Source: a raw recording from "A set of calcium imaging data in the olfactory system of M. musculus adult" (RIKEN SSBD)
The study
The dataset is in vivo two-photon GCaMP imaging (Olympus FV1000) of the adult mouse olfactory system: sensory neuron cell bodies, their axon terminals in olfactory bulb glomeruli, and mitral/tufted cells. It compares activity during nasal airflow and during odors at several dilutions.

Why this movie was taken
It is one of several repeated trials in the same field (posterior3) at airflow rates including 50, 100 and 300 (probably mL/min); this is rate 50, trial 1. GCaMP (variant not recorded) is in olfactory sensory neuron axon terminals in glomeruli and brightens when calcium rises. Both panels show the same 509 x 509 µm field (1.99 µm per pixel). Left: fluorescence, fixed contrast, lightly smoothed. Right: dF/F against the 0-9 s mean, blurred by 4 µm: black no change, red +12%, yellow +32%, white +60% or more, blue -10%, cyan -20%. There are 104 frames, 0.429 s apart, each a 3-frame running mean, from 0.0 to 44.2 s. Airflow times are not recorded; onset near 13 s is only inferred from other sampled trials of the series, and the end is unknown. There is no motion or bleaching correction. Single sniffs cannot be resolved, and fast flicker or banding may be aliasing. The recording was not chosen for its content and may be uneventful.

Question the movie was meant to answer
Does calcium in the sensory axon terminals change during nasal airflow at this rate, and if so, where and when?

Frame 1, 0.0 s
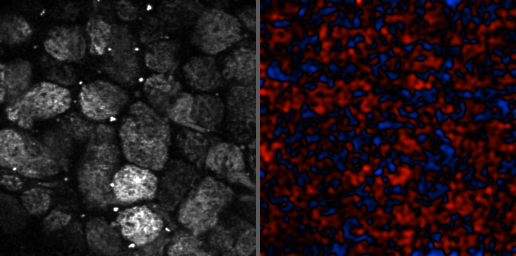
The axon terminals of olfactory sensory neurons are at rest, packed into the glomeruli of the olfactory bulb. Each rounded territory, many of them 80-100 µm across, is one glomerulus. From other work, each collects axons from neurons in the nose that express the same odorant receptor, and passes their glutamate signal to mitral, tufted and periglomerular cells. Tapering strands joining a few glomeruli on one side are probably axon bundles entering from the nerve layer. The dark gaps are likely periglomerular cell bodies and other tissue without GCaMP.

When spikes reach the terminals, calcium channels open and GCaMP brightens. Many sensory neurons are also known to respond to mechanical force, so airflow alone might excite some of them, as might trace odors or altered sampling of the nasal air. The trial asks which glomeruli respond to a rate of 50.

No glomerulus stands out as active yet: the dF/F changes are small, mixed in sign and do not follow glomerular outlines, as expected from noise around baseline. Two neighbouring glomeruli have much brighter resting fluorescence, but this could reflect GCaMP level, axon density, focal depth or resting calcium, so it does not by itself mean greater activity.

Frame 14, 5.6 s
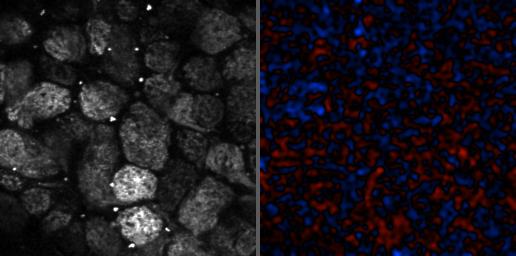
The sensory axon terminals remain at rest, and no glomerulus shows a calcium response of its own. Fluorescence across the field lies slightly above its baseline mean until about 2.6 s, slightly below it at 3.9-4.7 s, and is mixed again by 5.6 s. Glomeruli and the gaps between them share this swing of a few percent, whereas receptor-specific input should raise some glomeruli and spare their neighbours. A small focus shift with breathing or pulse, or early bleaching, is therefore more likely than firing, although a weak common change in spontaneous input cannot be excluded.

At 5.6 s a thin arc brightens along one border of the upper of the two brightest glomeruli. A slight sideways movement of the tissue would do this, whereas active terminals should brighten the interior. The lower one has a faint patch inside it, but it is no stronger than the surrounding flicker. This quiet period sets the level that any airflow response must exceed.

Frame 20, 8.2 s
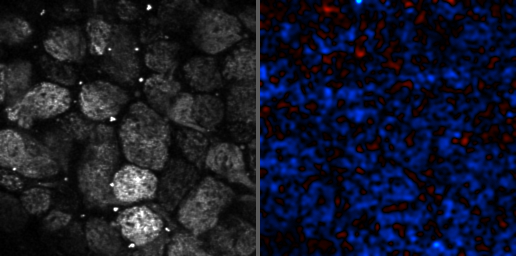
The sensory axon terminals still show no glomerular response. From about 7.3 s most of the field slips below its baseline mean, and by 8.2 s the fall reaches glomeruli and the gaps alike, except for scattered patches mainly toward one edge. Periglomerular cells can reduce calcium entry into these terminals through GABA-B and dopamine D2 receptors, but that should dim glomeruli rather than the spaces between them. A slight focus shift or tilt of the bulb is therefore more likely, possibly with some bleaching; a small drop in spontaneous input could be hidden within it.

The arc beside the bright glomerulus persists at 6.0 s, then breaks up by 6.4 s. A small dip in the neighbouring dim glomerulus lasts from 6.0 to 6.9 s and fades too. It fills only part of that glomerulus and is weak, so local tissue movement explains it at least as well as quieter axons.

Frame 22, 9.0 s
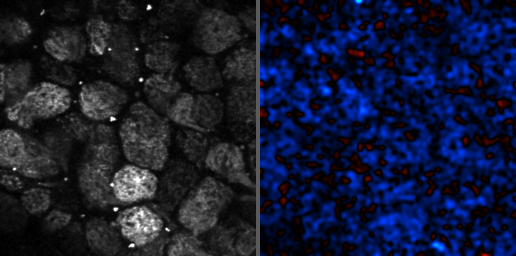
The sensory axon terminals stay quiet, and no glomerulus shows a calcium response. The slight field-wide fall seen at 8.2 s continues through 9.0 s in glomeruli and gaps alike, which still fits a small focus shift or bleaching better than a loss of input to particular receptor types.

Slightly deeper dips persist at the lower side of one moderately bright glomerulus and at the facing edge of its neighbour. Neither dip fills its glomerulus, as a shared drop in firing of its axons probably would. Because each frame averages three, some persistence is expected even from noise.

This closes the baseline period. The terminals now sit a few percent below its mean, so a later return to zero dF/F across the whole field would not by itself show activation. A convincing airflow response should rise above the mean and follow the outlines of individual glomeruli.

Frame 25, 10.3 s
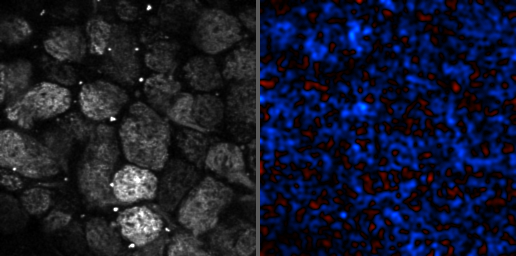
The sensory axon terminals remain quiet, with no glomerulus rising above baseline as a unit. The shared fall weakens between 9.0 and 10.3 s. Small rises and falls are mixed again in glomeruli and gaps alike, so this partial recovery is more likely a focus change than returning input.

A few dips of roughly 10% are more local. The one on the lower side of a moderately bright glomerulus is present at both 9.0 and 10.3 s, frames that probably share no raw scans, so averaging alone would not explain it. From 9.4 s, dips also settle over a small elongated glomerulus and part of its neighbour. The elongated one roughly follows the glomerulus, so less spontaneous firing or presynaptic inhibition is possible there. Meanwhile a thin strip brightens along the upper border of the large bright glomerulus beside the first dip. A brightening edge near a dimming opposite edge suggests slight tissue shift, which could account for some of these dips.

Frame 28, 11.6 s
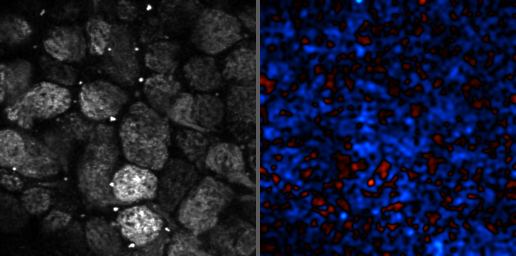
The sensory axon terminals still show no calcium response that fills a glomerulus, and most of the field remains slightly below its baseline mean through 11.6 s. The 10.3 s dips over the small elongated glomerulus and part of its neighbour largely fade by 10.7-11.2 s, weakening the case for lasting presynaptic inhibition there.

On the lower side of the moderately bright glomerulus, the dip persists but now lies closer to its border. From 10.7 s another shallow dip spreads across the boundary between the large central glomerulus and the dim one beside it. Separate receptor-specific axon populations would not be expected to dim together in adjoining parts only, so a local focus or tissue shift is more likely, though quieter input is not excluded.

From 10.7 s, a rise also persists along the upper-left border of the upper of the two brightest glomeruli, not across its interior. Like the arc at 5.6 s, it suggests movement rather than activated terminals.

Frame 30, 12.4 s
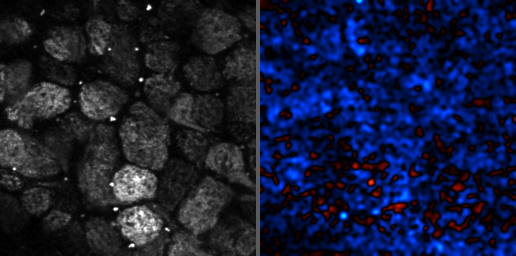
The sensory axon terminals still show no calcium rise that fills a glomerulus. The shared fall deepens again between 11.6 and 12.4 s, but mainly across the upper and middle field, while the lower part stays mixed. A fall this broad, crossing glomeruli and gaps, fits a slight tilt or focus change better than less firing in many receptor types at once, though a small drop in spontaneous input could be hidden within it.

The upper borders of both brightest glomeruli now carry thin rises while their interiors do not brighten together, which suggests the tissue has shifted slightly. The dip between the central glomerulus and its dim neighbour weakens. Another returns over the small elongated glomerulus, strongest along one edge. The bright glomerulus to the upper left comes closest to dimming as a unit, falling about 6% across most of its outline. That is only a few percent beyond the shared fall, so quieter input there is possible but not established.

If airflow begins near 13 s, as inferred, the terminals enter it without detectable activation, slightly below their baseline mean.

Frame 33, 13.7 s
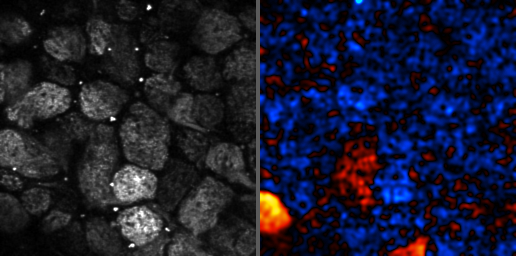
The sensory axon terminals of three glomeruli now take up calcium, the first responses in this trial that follow glomerular outlines. A dim glomerulus at the field edge leads: it is silent at 12.9 s, rises by roughly 10% at 13.3 s, and averages about 20-25% at 13.7 s. By then part of a second, below the two brightest, has risen by about 15%, while the tall dim one beside the large central glomerulus shows only a patchy rise of about 4%. Their neighbours and the gaps stay near or below baseline, which a focus shift would not do.

Such selectivity suggests that particular receptor types began firing, opening presynaptic calcium channels. The timing fits the inferred airflow onset near 13 s, but cannot separate mechanical excitation from trace odor. The staggered onsets may reflect different sensitivity or the detection threshold, since frame averaging blurs timing.

The two brightest glomeruli do not join in, and the upper one dims slightly inside, so resting brightness did not predict responsiveness. Because the detector offset is not removed, dF/F in these dim responders is probably understated, so their rises should not be compared in size with those of brighter glomeruli.

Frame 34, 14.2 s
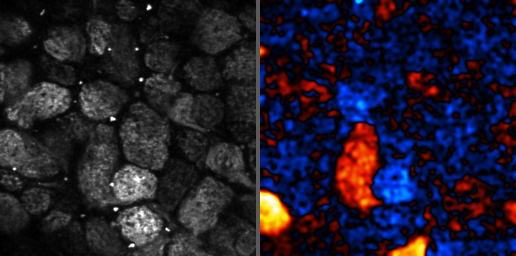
The sensory axons of the three responding glomeruli keep loading calcium, and the response now spreads through whole axon populations. The tall dim glomerulus roughly triples its patchy rise of 13.7 s, reaching about 10-14% from end to end with a sharp border. That is expected if its axons share one receptor and are driven together. The edge glomerulus climbs to about 35%, and the one cut off below the two brightest to about 30%. Slivers of glomeruli cut off at two other places along the field's sides begin to rise as well. The continuing climb suggests repeated spiking, although frame averaging stretches it.

The upper of the two brightest glomeruli, directly beside the tall one, now lies about 10% below baseline across most of its interior, and the moderately bright one above the tall one about 7%. Roughly half or more of each loss was already there before the response, but both deepen while the shared fall recedes. Reduced spontaneous firing or presynaptic inhibition is therefore now plausible, possibly driven by active neighbours. The lower bright glomerulus hardly changes, which argues against simple bleaching, but local focus change remains possible.

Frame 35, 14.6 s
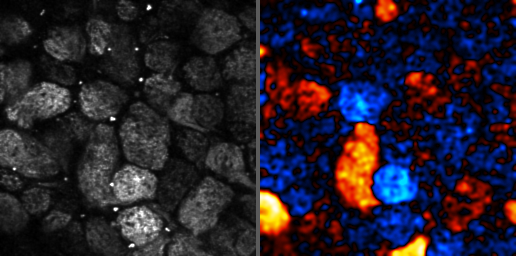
The sensory axons now diverge by receptor population: some glomeruli load more calcium while others drop below baseline. The tall glomerulus climbs from about 12% to 20%, with patches near 30%, the edge glomerulus holds near 35%, and the one below the two brightest rises further. Another, cut off by the opposite side of the field, reaches almost 20%, the small glomerulus at the field's top edge about 15%, and part of a bright one to the upper left about 10%, with patchy rises in two others. More axon populations are probably being recruited, or are only now crossing the noise.

The dips in the upper of the two brightest glomeruli and the moderately bright one above the tall one deepen to roughly 10-15% and now fill their outlines. Opposite changes meeting at sharp borders make focus drift a weaker explanation than at 14.2 s. Their axons may be firing less spontaneously, or neighbours may be recruiting presynaptic inhibition. In other work such inhibition acts mostly within a glomerulus (reviewed in PMC7335155), so reduced firing in the nose is at least as plausible.

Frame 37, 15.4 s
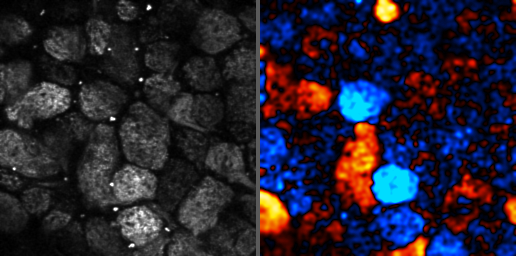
The sensory axons now follow different time courses: the early responders are past their peak while late ones still climb and the suppressed ones keep falling. The tall glomerulus slips back a little, mainly at its lower end and flank, and the edge glomerulus and the one below the two brightest also decline. The small top-edge glomerulus instead more than doubles to nearly 40%, and the one cut off by the side of the field opposite the edge glomerulus still creeps up to about 20%. Receptor adaptation or presynaptic inhibition could curb the early responders, but the later risers suggest that the stimulus has not simply ended.

The upper of the two brightest glomeruli reaches about -20%, as does much of the moderately bright one. Such large, outlined losses imply that their terminals held appreciable resting calcium, probably from ongoing firing, which is being cleared as input falls. Shallower dips now fill the lower bright glomerulus, one at the side edge and one beside the bottom responder. Suppression therefore seems to be spreading to more axon populations, though a small focus contribution remains possible.

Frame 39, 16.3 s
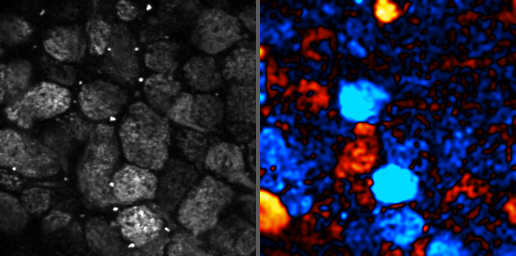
The activated sensory axons are now clearing calcium at different rates, while the suppressed ones keep losing it. The bottom responder falls from about 20-25% to a weak remnant, and the tall glomerulus drops from about 15% to 7% on average. The edge glomerulus and the small top-edge one decline only slightly, to about 25% and 35%. One shared GCaMP decay would not easily give such different rates, so some axon populations are probably still firing while others adapt, are inhibited presynaptically or lose their drive. The late risers have also turned down, so they no longer argue strongly for a continuing stimulus.

The tall glomerulus fades first at its lower end, while its narrow top persists near 15%. It may therefore include overlapping glomeruli rather than the single axon population suggested at 14.2 s.

The two strongly suppressed glomeruli pass the -20% limit of the dF/F map across most of their interiors. The fluorescence image, which does not share that limit, shows them still dimming, by about a third from baseline. Their continuing loss suggests that ongoing firing has not resumed. Shallower dips strengthen in the side-edge glomerulus and those near the bottom.

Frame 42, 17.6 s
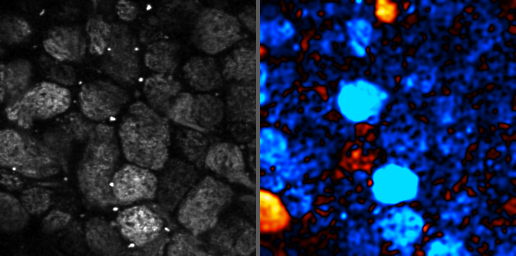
The sensory axon terminals shift further from activation towards suppression. The tall glomerulus clears nearly all its extra calcium, leaving patches near 10%, while the bottom responder and the weak rises to the upper left sink to baseline or just below. These populations have probably lost most of their extra spiking through adaptation, presynaptic inhibition or weaker drive. The edge glomerulus barely declines and stays near 25%, so its axons are probably still firing. The small top-edge one falls faster, from about 35% to 25%.

The two strongly suppressed glomeruli remain beyond -20%, their resting fluorescence now cut by nearly 40%, and the loss extends into the flank of the moderately bright one that had lagged. The small elongated glomerulus near the top gains an outlined dip of about 13%, and the lower bright one deepens to about -16%, so suppression is still reaching more populations. A faint fall across glomeruli and gaps could reflect focus or bleaching, but it is too small and diffuse to explain these outlined losses.

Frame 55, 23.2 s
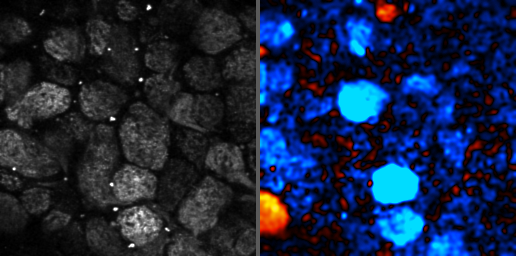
The sensory axons settle into a sustained pattern: one population stays active, others return to rest, and the suppressed ones stay suppressed. The edge glomerulus declines only slightly, remaining above 20% about ten seconds after its onset. This probably requires continued spiking, since GCaMP should clear within a few seconds, so its drive probably persists. The small top-edge glomerulus falls unevenly to about 15-17% by 20 s and about 11% by 23.2 s, as adaptation or fading drive would produce, while the tall one loses its remaining rise.

The two strongly suppressed glomeruli reach a floor at about 40% below their resting fluorescence from roughly 20 s. Their suppression outlasts the tall neighbour's response, weakening the idea that its activity drives presynaptic inhibition in them; a lasting drop in spontaneous firing fits better. The lower bright glomerulus deepens to about -17%, while the side-edge and bottom dips ease slightly. The small glomerulus bordering the edge one is also held about 8-10% below baseline.

The dim mid-field glomerulus, weakly raised near 15 s, now carries a dip of about 10%, strongest in its upper part. This sequence fits activation giving way to suppression, though slight tissue shift could contribute to the partial shape.

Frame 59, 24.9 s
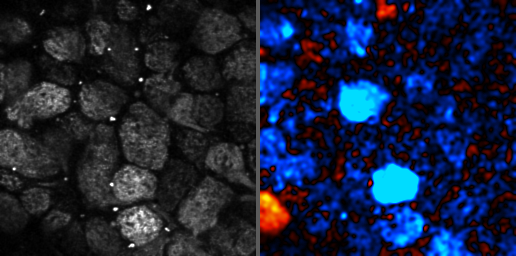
The suppressed sensory axon populations begin to regain calcium almost together, as if whatever held them down had stopped. From about 24-24.5 s the lower of the two brightest glomeruli, the side-edge one, the small elongated one near the top and two small ones next to the edge glomerulus all turn upward. The dF/F map keeps the two strongly suppressed glomeruli at its limit, but the fluorescence image shows them turning too, from about 42% below rest at 24.0 s to 36% at 24.9 s. Spontaneous firing is probably resuming in these axons.

The edge glomerulus takes a matching step down, from about 21% to 17%, and the bottom responder returns from slightly below baseline to it. Changes of opposite sign in outlined glomeruli are not what a focus shift would give. In the rate-300 trials of this field, strongly activated glomeruli collapse between 23.2 and 24.9 s. Airflow therefore probably ended near 23.5 s here as well, about ten seconds after it began, although no stimulus record confirms it.

The dip in the dim mid-field glomerulus eases over the same second, as release from suppression would. The edge glomerulus keeps most of its rise, so its calcium outlasts the probable end of the drive.

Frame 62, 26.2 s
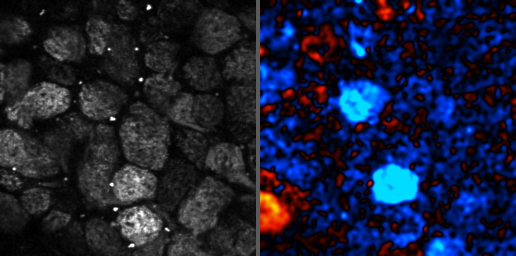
The suppressed sensory axons continue to regain calcium, and recovery now becomes visible on the dF/F map in the strongly suppressed populations. The moderately bright glomerulus breaks up from 25.3 s, and by 26.2 s its flank is nearer -12%. The upper of the two brightest glomeruli shows only a few small breaks there, but its fluorescence has recovered just as far: both are now about 28% below rest, up from more than 40%. The two populations are therefore recovering in step, probably as spontaneous firing resumes.

The lower bright glomerulus eases further, to about 5% below baseline with a stronger rim, and the small one near the top partly recovers but keeps a deep lower tip. Gaps and most other glomeruli do not rise with them, so a focus change is less likely.

The edge glomerulus levels off near 17% after its step down, while the small top-edge one weakens to about 7%. Calcium that stays up after the probable end of airflow suggests lingering stimulation or prolonged firing in that receptor population. The bright upper-left glomerulus shows a weak partial rise near the noise, but the small one bordering the edge glomerulus has crossed from suppression to slightly above baseline, as a rebound would.

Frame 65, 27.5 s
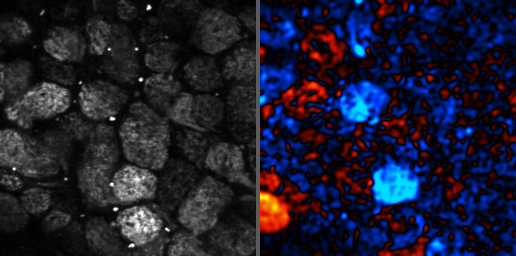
The strongly suppressed sensory axons keep regaining calcium, and both populations are now clearly above the map's limit. In the upper of the two brightest glomeruli the upper part climbs from 27.0 s, while the lower part stays near -20%; the moderately bright one keeps an oblique streak and its lower end near that level. In the fluorescence image both are roughly 20% below rest, about halfway back. Spontaneous firing is probably resuming in both, although the uneven recovery may also reflect overlapping axon groups or local tissue shift.

The edge glomerulus does not fade further during this recovery and holds near 17-18%, so the two kinds of response do not end together. The small top-edge glomerulus has nearly reached baseline.

The small glomerulus bordering the edge one now stands almost 10% above baseline after being suppressed until about 24 s, which looks like rebound firing. The bright upper-left glomerulus extends its rise to about 7% over much of its upper half. Renewed firing is possible, but a partial rise there, a ring-like one in the glomerulus above and a faint lift across the middle of the field leave room for a focus contribution.

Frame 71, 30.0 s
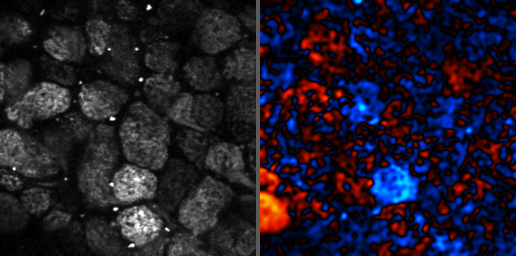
The suppressed sensory axons keep regaining calcium, so spontaneous firing is probably still resuming. The upper of the two brightest glomeruli leaves the display limit almost everywhere by 28.3 s and reaches roughly -10 to -15% by 30.0 s. The moderately bright one now pulls ahead, mostly within 10% of baseline except for a small core. A gradual climb over several seconds suggests slowly returning input rather than sudden release, since GCaMP itself can rise faster. The lower tip of the small glomerulus near the top also recovers.

The edge glomerulus loses little and remains near 17%, so its axons are probably still firing above rest although airflow has probably stopped. The small glomerulus bordering it holds a rise of about 10%. Since it was suppressed until about 24 s, this looks more like rebound after suppression than late recruitment.

The upper-left ring fills in to cover most of its glomerulus by 28.8 s, which weakens an edge-shift explanation. A weaker rise emerges in a dim glomerulus across the field from 29.2 s. Both may reflect increased firing, but a focus contribution remains possible.

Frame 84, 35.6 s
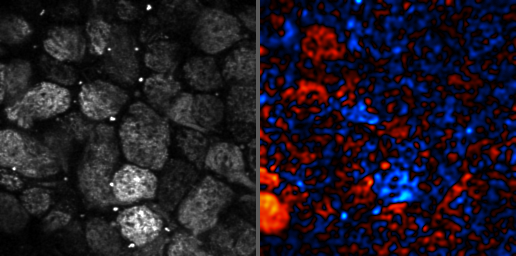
The suppressed sensory axons regain calcium more slowly now, as the upper of the two brightest glomeruli goes from roughly -10 to -15% at 30.0 s to a patchier, shallower deficit by about 32.6 s, then barely changes through 35.6 s. Spontaneous firing has probably resumed in much of this population without fully returning. The moderately bright glomerulus keeps a remnant mainly on its lower side, where a dip already existed before the response, so tissue shift may explain that part better than lasting suppression.

The edge glomerulus holds near 15%, fading only slowly, so its axons probably keep firing above rest. The small glomerulus bordering it also stays about 10% up. The upper-left glomerulus that had filled in from a ring keeps a rise of about 6% within its outline, which fits rebound firing after airflow better than a focus change. The bright one below it rises mainly along its upper part, where movement remains possible. The weak rise across the field fades by 31.8 s, so it was not lasting recruitment.

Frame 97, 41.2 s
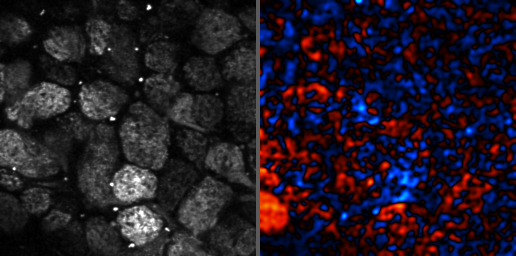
The sensory axons drift back toward rest, but neither the strongest activation nor the deepest suppression has fully ended. The edge glomerulus eases from about 15% to 13%, still outlined some 28 s after its onset. So slow a fall looks like gradually weakening firing rather than indicator decay, since GCaMP should clear within seconds. If airflow ended near 23.5 s, this calcium has outlasted it by more than 15 s, perhaps because a stimulus lingers in the mucus or these axons shut off slowly.

The upper of the two brightest glomeruli regains a little more calcium by 37-39 s, then stalls at a patchy deficit averaging 5-6%, so its spontaneous firing may still be below its starting level. A small focus change or bleaching could contribute, but most neighbours share no such loss.

The upper-left glomerulus that filled in from a ring loses about half of its rise from 39.5 s, as transient rebound firing would. The bright one below keeps mainly its upper rim, and the lower bright one a strip along its upper border, so tissue shift remains likely in both.

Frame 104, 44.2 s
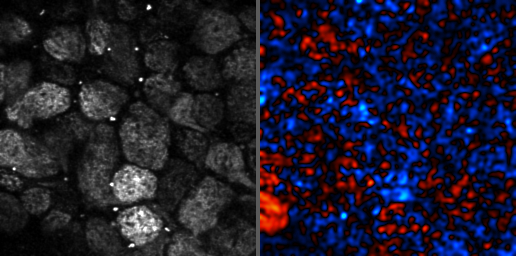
The trial ends with the sensory axons only partly back at rest. The edge glomerulus still holds a rise of about 12% at 44.2 s, some 31 s after onset and about a third of its peak, far longer than GCaMP clearance. Its axons are therefore probably still firing above rest, roughly 20 s after the probable end of airflow, although slow baseline drift could add to so small a signal. The small glomerulus bordering it also stays a little above baseline.

In the upper of the two brightest glomeruli, the patchy deficit does not recover further and is strongest near its lower border. A rise faces it along the adjoining border of the lower bright glomerulus. Such a pair suggests slight tissue movement, so the lasting suppression I inferred at 41.2 s is less secure. Weak rises in part of the central glomerulus and the large lower one fade, while much of the field sinks slightly, as with focus change or bleaching.

Overall, calcium changed selectively from about 13.3 s: some axon populations activated briefly, one persistently, and others were suppressed until about 24 s, although mechanical and trace-odor drive cannot be separated.

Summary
Each glomerulus gathers axons from olfactory sensory neurons that, from other work, share one odorant receptor. Spikes open presynaptic calcium channels, so GCaMP reports drive to each population, adjusted by local inhibition. Until about 12.9 s the terminals showed only weak shared drift and mostly partial, edge-like changes.

From 13.3 s selected populations loaded calcium: first an edge glomerulus, then one near the bottom, the tall dim one and one cut off by the opposite side, with the small top-edge one nearly 40% up by 15.4 s. From about 14.2 s, the upper of the two brightest glomeruli and a moderately bright one lost calcium, passing -20% on the dF/F map and dimming by about 40% in the fluorescence image, probably because ongoing firing fell.

Most activated terminals faded within several seconds, through adaptation, inhibition or weaker drive. Most of the suppressed ones turned upward together near 24-25 s, a few small or dim glomeruli rebounding above baseline, and by 44.2 s the outlined loss was nearly gone. The edge glomerulus stepped down at the same time, then decayed slowly from about 17% to 12%.

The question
Calcium in the sensory terminals does change, in both directions and only in some glomeruli. The movie shows where and when clearly, but only partly why.

At 11.6 s no glomerulus responds as a unit. By 15.4 s activated and suppressed glomeruli meet at sharp borders, which focus change or bleaching would not readily produce. At 26.2 s suppression is lifting and most activation has faded; at 44.2 s mainly a reduced edge response is left.

Two other trials at rate 50 repeat the main activated and suppressed glomeruli with onset near 13.3 s and release near 24 s, and two at rate 300 collapse at 23.5-25 s. The responses are therefore locked to a common epoch, probably airflow from about 13 to 23.5 s, though its times are unrecorded and I saw no trial without airflow. Mechanical drive, trace odor and altered sampling all remain possible. In other work, airflow excites sensory axons in about half of glomeruli, by amounts that differ between them (PMC13116878).

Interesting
1. Suppression was deep, outlasted the tall neighbour's activation, and lifted almost at once in many populations. Airflow may clear ambient odor that sustains firing, or presynaptic inhibition may act, although that is largely intraglomerular (PMC7335155). I am confident of the suppression, unsure of its cause. Filtered air with and without odor, cell-body imaging in the nose, and GABA-B or D2 blockers at the bulb would separate these.

2. The edge glomerulus stayed raised for some 31 s, about 20 s past the probable end of airflow. It persists in another rate-50 trial but decays to a few percent in a third, and at rate 300 it rises briefly and is then suppressed. A lingering stimulus, slow shut-off or drift could contribute. Timed airflow steps of different lengths and rates, with repeats, would test this.

3. The small glomerulus bordering the edge one swung from about -9% to +10% after 24 s, and did so in other trials, more weakly in one, so rebound firing is likely. The upper-left glomerulus shows a weak ring at 15.4 and 26.2 s and a fuller late rise of about 6%; its ring could instead come from movement, so I have low confidence there. Motion-corrected stacks with a calcium-insensitive marker would test both.

